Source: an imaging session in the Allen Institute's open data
# One picture, many ensembles: visual cortex in a mouse that stops working

The same photograph flashes again and again in front of a mouse. In its primary visual cortex, one set of neurons answers flash after flash. Then, between one flash and the next, those cells fall silent and another set takes over. Seconds later the first set returns. Nothing on the screen has changed.

Such handovers happened hundreds of times in this session. When the mouse gave up its task halfway through the hour, the cortex also changed which set it usually used. This looks like motivation rewriting a sensory code, but the details point to something simpler: the mouse was probably moving its eyes. No eye record was available, so that remains an inference. The most superficial neurons were the least affected by the handovers and the most sensitive to a real change of picture.

## The circuit and the experiment

Primary visual cortex (V1) receives its main thalamic input in layer 4. Neurons there respond to contrast in small patches of the retinal image and drive layers 2 and 3, which combine that input with signals from neighbours and from other areas.

The mouse was a head-fixed, five-month-old female whose neurons, excitatory and inhibitory alike, expressed the calcium indicator jGCaMP8s, confined largely to cell bodies. Eight stacked planes, each 400 µm wide, were imaged 10.7 times a second and yielded 3,773 cells. Activity is given as fractional brightening, ΔF/F.

The planes lay at nominal depths of 38 to 277 µm, normally layers 1 to 3, but the tissue suggests a larger span. The top plane held only about 100 scattered cells, as at the border of layers 1 and 2. The planes at 172–232 µm held small, densely packed cells resembling layer 4. The deepest held larger, sparser cells that may be upper layer 5. These assignments rest on appearance alone.

The mouse was at the training stage that introduces natural pictures. One of eight pictures flashed for 250 ms every 750 ms, and licking when it changed earned water. Five minutes of grey screen preceded and followed the hour-long task, and a 30-second film played ten times at the end.

For 27 minutes the mouse reported 73 of 75 changes, with a median delay of 0.46 s, while also licking at about a fifth of unchanged flashes. Then, having earned about half a millilitre, it all but stopped, and reported only 12 of the remaining 164. It even ignored most of 12 further changes that came with free water. These periods are called "working" and "idle" below. The wheel sensor gave no signal, so whether the mouse ran is unknown.

## 1. Different cells represent a picture once the mouse quits

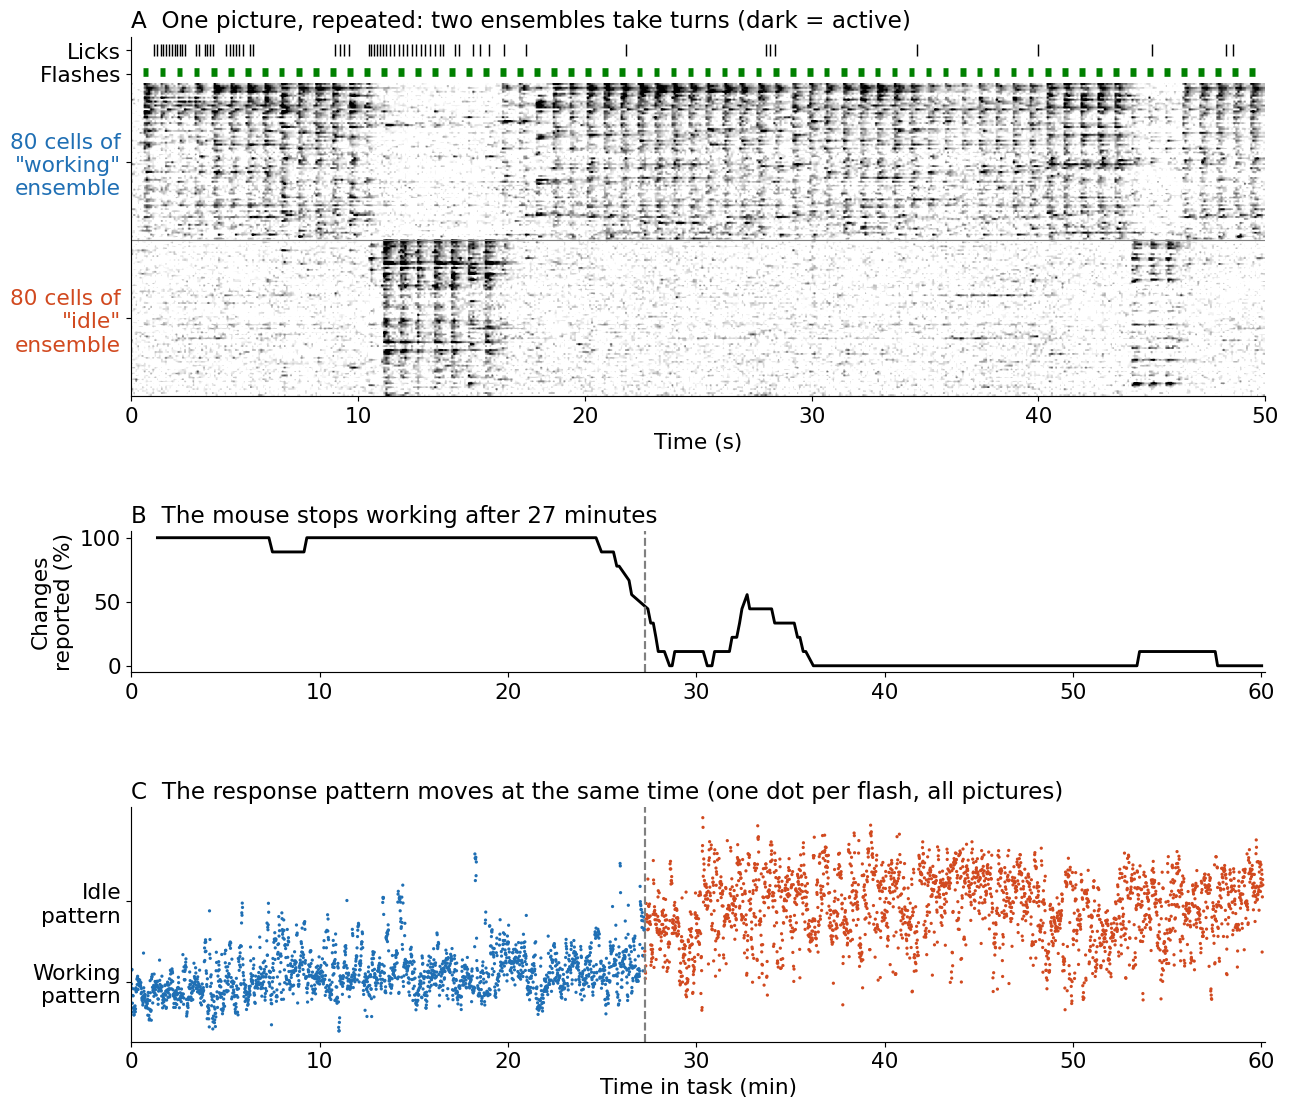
Within either period, the population's picture preferences were stable. Separate sets of presentations gave patterns that correlated at 0.88 during work and 0.92 during idleness. Between the periods the correlation was only 0.58. Among strongly driven cells, 81–91% kept their favourite picture within a period, but only 44–50% kept it across the divide. The picture-specific response stayed about the same size. It was carried partly by different cells.

The shift was a step, completed within a few minutes of the collapse in performance (panels B and C). Brief presentations of a picture 7–13 minutes apart correlated at 0.48–0.49 if both fell on the same side of the step, and at 0.32 if they straddled it. Elapsed time therefore explains little.

Nor does the microscope explain it. The focal planes drifted by less than 1 µm. The shift was equally clear in uncorrected fluorescence and in the 282 cells whose resting brightness changed by less than 1%. It also persisted when flashes near licks were left out.

Arousal is known to produce apparent drift in visual responses (Sadeh and Clopath, 2022, eLife). But a simple change in each cell's excitability would scale all its responses together. Here, among 671 cells whose responses to exactly two pictures changed, about half gained for one picture and lost for the other. The cells behaved as though their input had changed.

## 2. Ensembles swap between one flash and the next

The "idle" pattern was available all along. In panel A above, an especially clear stretch of the working period, it appears for about five seconds while the mouse is licking vigorously. It is therefore no direct signature of lost motivation.

Call it a jump when the response to an unchanged picture moves, in one flash, more than half the distance between the working and idle patterns. There were 389 jumps: 2.7 per minute during work and 11.3 per minute afterwards. Other definitions gave nearer a twofold rise. Only one idle jump in eight had a lick within 1.5 s.

Jumps were large. Successive responses to the same picture normally correlated at 0.39. Across a jump they correlated at 0.20, not far above the 0.12 across a real change of picture. They also involved the whole imaged depth at once. When the upper four planes jumped, the lower four moved the same way on the same flash in 99% of cases.

Two ensembles that inhibit each other could alternate like this. If they were strongly wired together within each group and opposed between groups, some trace should remain without a picture. During their picture, cells correlated at 0.23–0.34 within an ensemble and at −0.16 between ensembles. On the grey screen the values were 0.04 and 0.03, against 0.03 for arbitrary pairs. The ensembles all but dissolved without the picture, which suggests that common visual input holds them together.

## 3. One continuous variable selects the cells

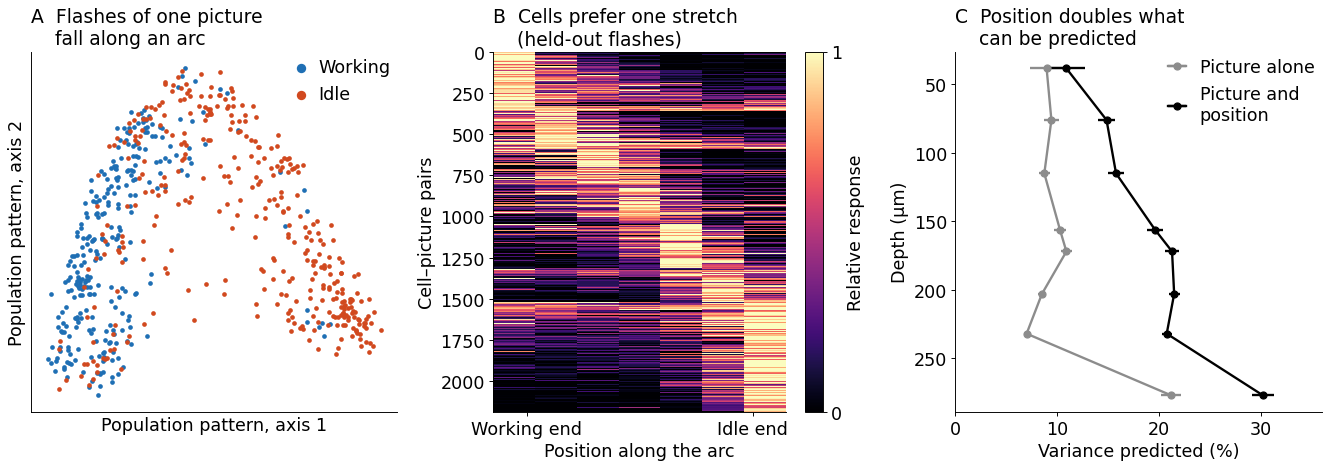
The two ensembles are the ends of a continuum. For six of the eight pictures, single-flash responses fell along a clear arc (panel A), the shape expected when cells take turns along a single dimension. Two separate sets of planes agreed on each flash's position along this dimension, with a correlation of 0.89.

Individual cells were tuned to that position (panel B). Among 2,185 strong pairings of a cell with a picture, the median response on held-out flashes was 0.53 ΔF/F at the best position and 0.02 at the worst. A quarter to a third peaked at intermediate positions, and in up to a fifth the held-out middle response was more than twice that at either end. Those cells cannot be explained by a blend of two fixed states.

Picture identity predicted 10% of the average cell's flash-to-flash variance on held-out presentations. Adding position, read from cells in other planes, raised this to 20%, whereas adding the period, working or idle, raised it only to 13%. Position alone predicted just 1%, because its effect on a cell depended on the picture. The gain was greatest in the layer-4-like cells, from 7% to 21% at 232 µm, and smallest in the top plane, from 9% to 11% (panel C).

Position also outlasted the picture. Its value just before a change predicted its value just after, although other cells were now responding. The correlation was 0.55 in the idle period and about 0.4 during work.

Much of the strongest shared "noise" between neurons came from this variable. Accounting for it cut the share of pairs with trial-to-trial correlations above 0.2 from 0.9% to about 0.4%. The weak background correlation of about 0.035 was untouched, so it has another source.

## 4. Two small groups of cells signal the direction of a jump

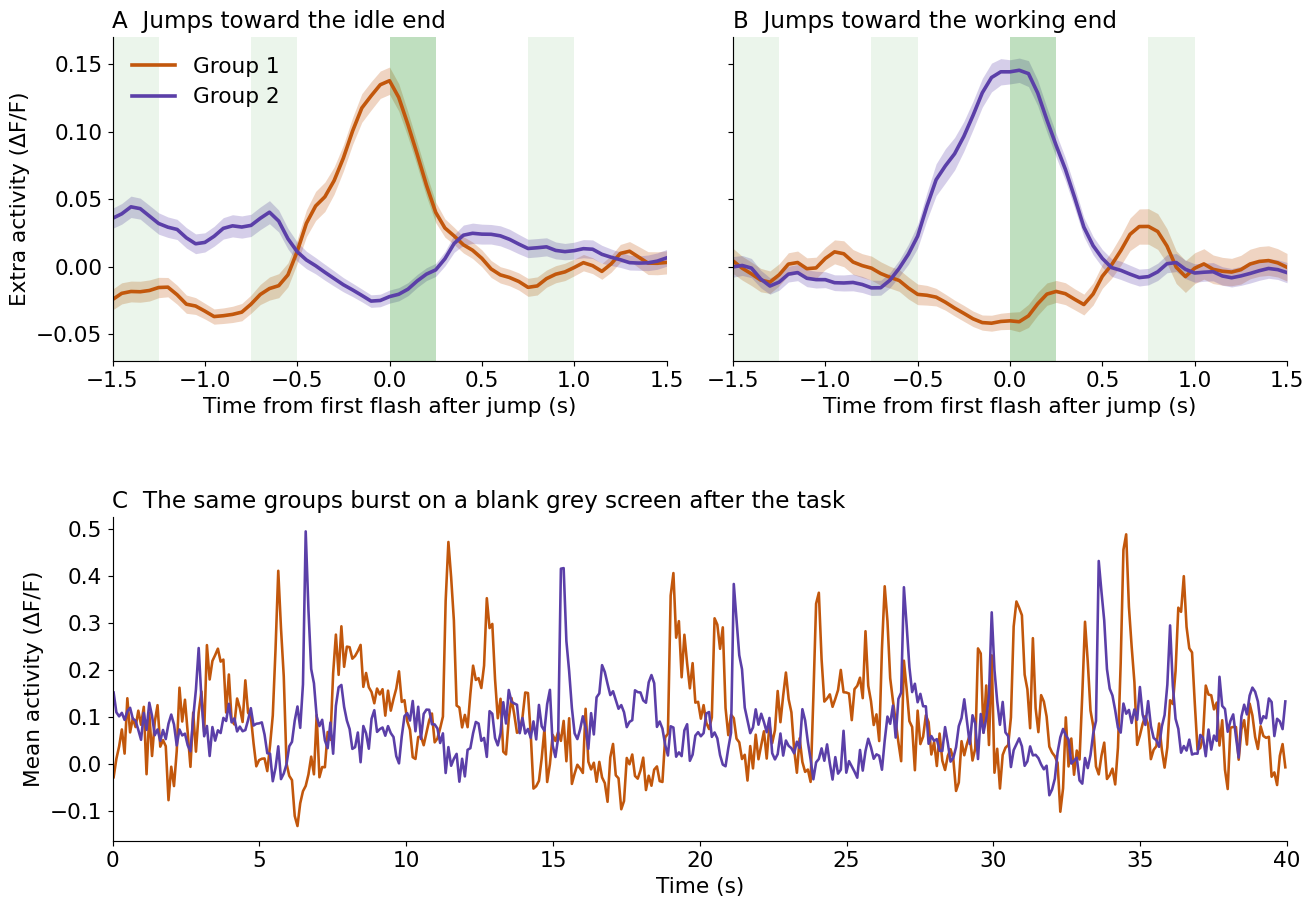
In the grey gap before the first altered response, other activity revealed what was coming. One group of 59 cells burst before jumps toward the idle end. Another of 128 cells burst before jumps toward the working end. Each burst averaged about 0.14 ΔF/F, while the opposite group dipped slightly (panels A and B; green bands mark flashes). Together these cells made up 5% of the population: 8–10% at 172–203 µm and about 2% or less in the top three planes. A clear burst marked about three quarters of idle jumps but fewer than half of working ones.

The groups did not depend on which picture was showing. Chosen using seven pictures, they gave the direction of 91% of idle jumps during the eighth, where always guessing the commoner direction would score 58%. During work they scored about 75%, against 64% for guessing. The signal was gone by the next gap.

The tissue itself seems to have shifted at these moments. Cells at opposite borders of the image brightened or dimmed according to the jump's direction, so some group members are probably artefacts of movement. But members away from the borders produced sharp calcium transients and by themselves gave the direction of 90% of idle jumps.

Unlike the picture ensembles, these groups kept acting together on a blank screen (panel C). Members in separate planes correlated, as group averages, at about 0.6, against zero for random groups. Bursts came about 19 times a minute in the idle period and on the grey screen afterwards. That was two to five times their rate before the task and during work, depending on how large a burst had to be to count. The idle state thus seems to have been a restless one, and it outlasted the pictures.

Eye movements would account for findings 1 to 4 together. Other work shows that head-fixed mice make rapid eye movements, or saccades, almost entirely along the horizontal axis, about three times a minute and about 11° in size. V1 neurons respond to them in a direction-selective way even on a grey screen, through input from the pulvinar nucleus of the thalamus (Miura and Scanziani, 2022, Nature). Such saccades accompany attempted head turns (Meyer, O'Keefe and Poort, 2020, Current Biology), which could also shift the tissue.

On this reading, the arc is horizontal eye position. A saccade triggers one of the two burst groups, and the next flash lands on a different part of the retina. Cells with small receptive fields then gain or lose the contours that drove them. The idle mouse would have looked elsewhere than the working mouse, and moved its eyes more.

Three observations call for caution. The idle rate is several times the published saccade rate. A shift of gaze should slide activity across the cortical map, and no consistent slide appeared, although the map was faint in so small a field. And flashes at roughly matched positions still differed between the periods, correlating at 0.72–0.79 against about 0.9 within a period. Pupil size, vertical gaze, running or a true effect of engagement could supply that remainder.

## 5. The top of the cortex favours real changes over jumps

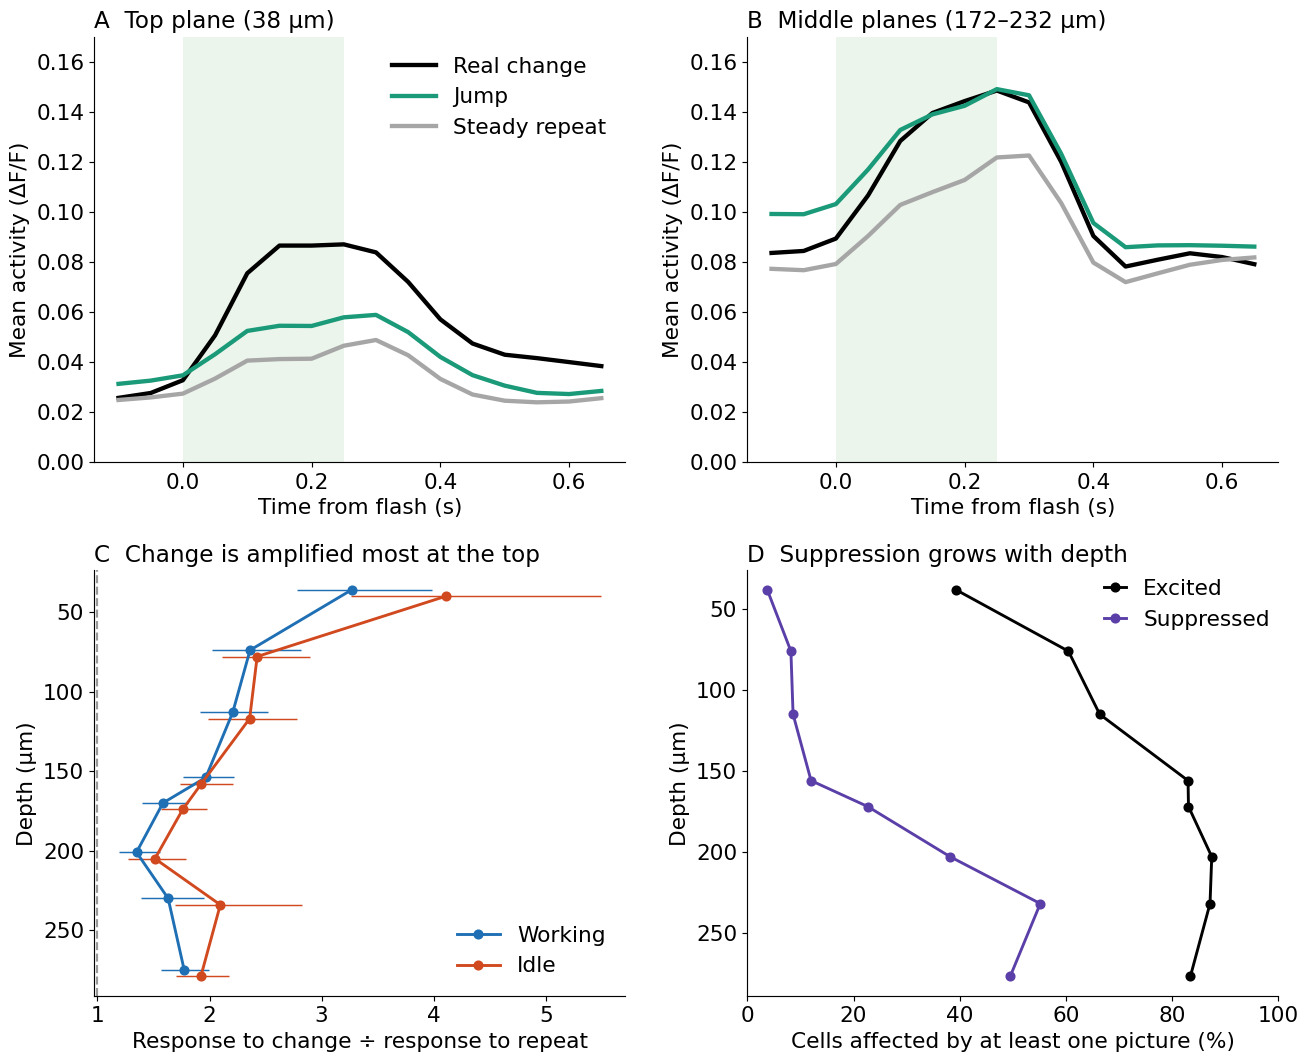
Jumps pose a problem for the animal. If it detected changes simply by noticing that different V1 cells were active, jumps would fool it. They did not appear to. During work, when it was not already licking, the mouse licked after 3 of 30 jumps, compared with 20% of other repeated flashes and 97% of real changes. The sample is small, but jumps clearly were not treated as changes.

The superficial cells made a similar distinction. In the idle period, when licking rarely interfered, a real change doubled activity in the top plane from 0.042 to 0.084 ΔF/F. A jump raised it only to 0.055 (panel A). Even the quarter of jumps that disrupted the deeper pattern as much as a real change gave the top plane only about a third of the change signal, against two thirds or more in the middle planes.

In the middle planes, the average jump and real changes reached the same level, 0.14 against 0.11 for steady repeats (panel B). Much of the rise with jumps began before the flash, however. Measured from the preceding gap, the middle planes favoured real changes over the average jump about as much as the top did.

The top plane was also the most sensitive to change in general. Its response to a new picture was three to four times its response to a well-repeated one. The ratio fell to 2.3 at 115 µm and 1.4 at 203 µm, then rose to 1.9 in the deepest planes (panel C). A new picture evoked 0.05–0.07 ΔF/F at every depth; the top stood out because it answered repeats so weakly. Change significantly boosted 41% of top-plane cells but only 9% at 203 µm. Across the population, most of the boost was gone by the second flash.

Electrical recordings have found adaptation already in layer 4 and an additional response to unexpected stimuli in layers 2 and 3 (Gallimore, Ricci and Hamm, 2023, preprint). One guess is that the topmost cells pool inputs over many positions, so that a displaced picture still meets an adapted circuit while a new picture does not. Their weak dependence on position fits this. Alternatively, a copy of the eye movement command may damp their response. This task cannot separate recovery from adaptation from a true signal of surprise.

## 6. The cortex keeps reporting what the mouse ignores

The mouse did not quit because V1 lost the information. Across all cells, a change evoked 1.8 times the repeat response during work and 2.0 times during idleness, with a similar depth profile. Missed changes evoked about 90% of the response to reported ones, while performance fell from 97% to 7%. Even that small loss was not specific to changes: nearly all misses came in the idle period, when responses to repeats were weaker too.

Picture identity survived as well. A linear readout trained on the working period named the picture on 98.5% of idle flashes using all the cells. With 100 random cells, accuracy fell from 93% within the working period to 77% across the divide. Enough cells keep part of their preference that a large population stays readable. The failure to respond probably arose downstream, where a detected change is weighed against the value of more water.

## 7. Responses are sparse, and suppression shows mainly in deeper cells

At least one picture excited 78% of cells by 0.05 ΔF/F or more, whereas scrambled flash times produced apparent responses in 0.3%. Strong responses were much rarer. A given picture drove only about 5% of cells above 0.2 ΔF/F, and the most responsive 5% supplied 31–43% of the summed excitation.

The median cell produced 3.3 large calcium transients a minute during the task and 1.3 on the grey screen. A typical transient reached 1.25 ΔF/F and was about 0.2 s wide at half height, close to the limit of the sampling. On an average flash, 4.5% of cells produced one. Silence often meant only that the right stimulus was missing: the film evoked a detectable, often weak, response in 91% of cells, including 82% of those that no picture excited.

At least one picture suppressed 27% of cells. The fraction was 4–12% in the upper four planes and about half in the two deepest (panel D above). In 58% of these cases activity fell below its grey-screen level, so those dips were not merely the fading of responses to the previous flash. Inhibition recruited by the flash is the likely cause. Calcium imaging reveals it only in cells that are already active, and grey-screen transients were about five times more frequent at 232 µm than at the top. The superficial cells may be inhibited just as much without showing it.

The deepest plane stood apart in reliability. Its median cell's response to the film correlated at 0.39 between repeats, twice the value in the planes just above, and it kept its picture preferences better than they did when the mouse quit. Larger cells give cleaner signals, but broader receptive fields would also make them less sensitive to gaze.

One further effect remains unresolved. As the mouse began drinking, mean activity at 203–232 µm fell by about three quarters. Roughly 30% of those cells dimmed below their resting level, which points to movement of the tissue, so this dip cannot be taken as evidence of inhibition.

## What the session shows

In this one mouse, a single hidden variable doubled the share of V1's activity that could be predicted from the picture alone. It jumped within a second, often with a direction-specific burst, and changed its habits when the animal stopped working. That it is eye position is the most economical explanation, and video of the eye would test it directly. Whatever its source, the layer-4-like cells followed it most closely, while the cells at the top of the cortex followed it least and best distinguished a new picture from a repeated one.

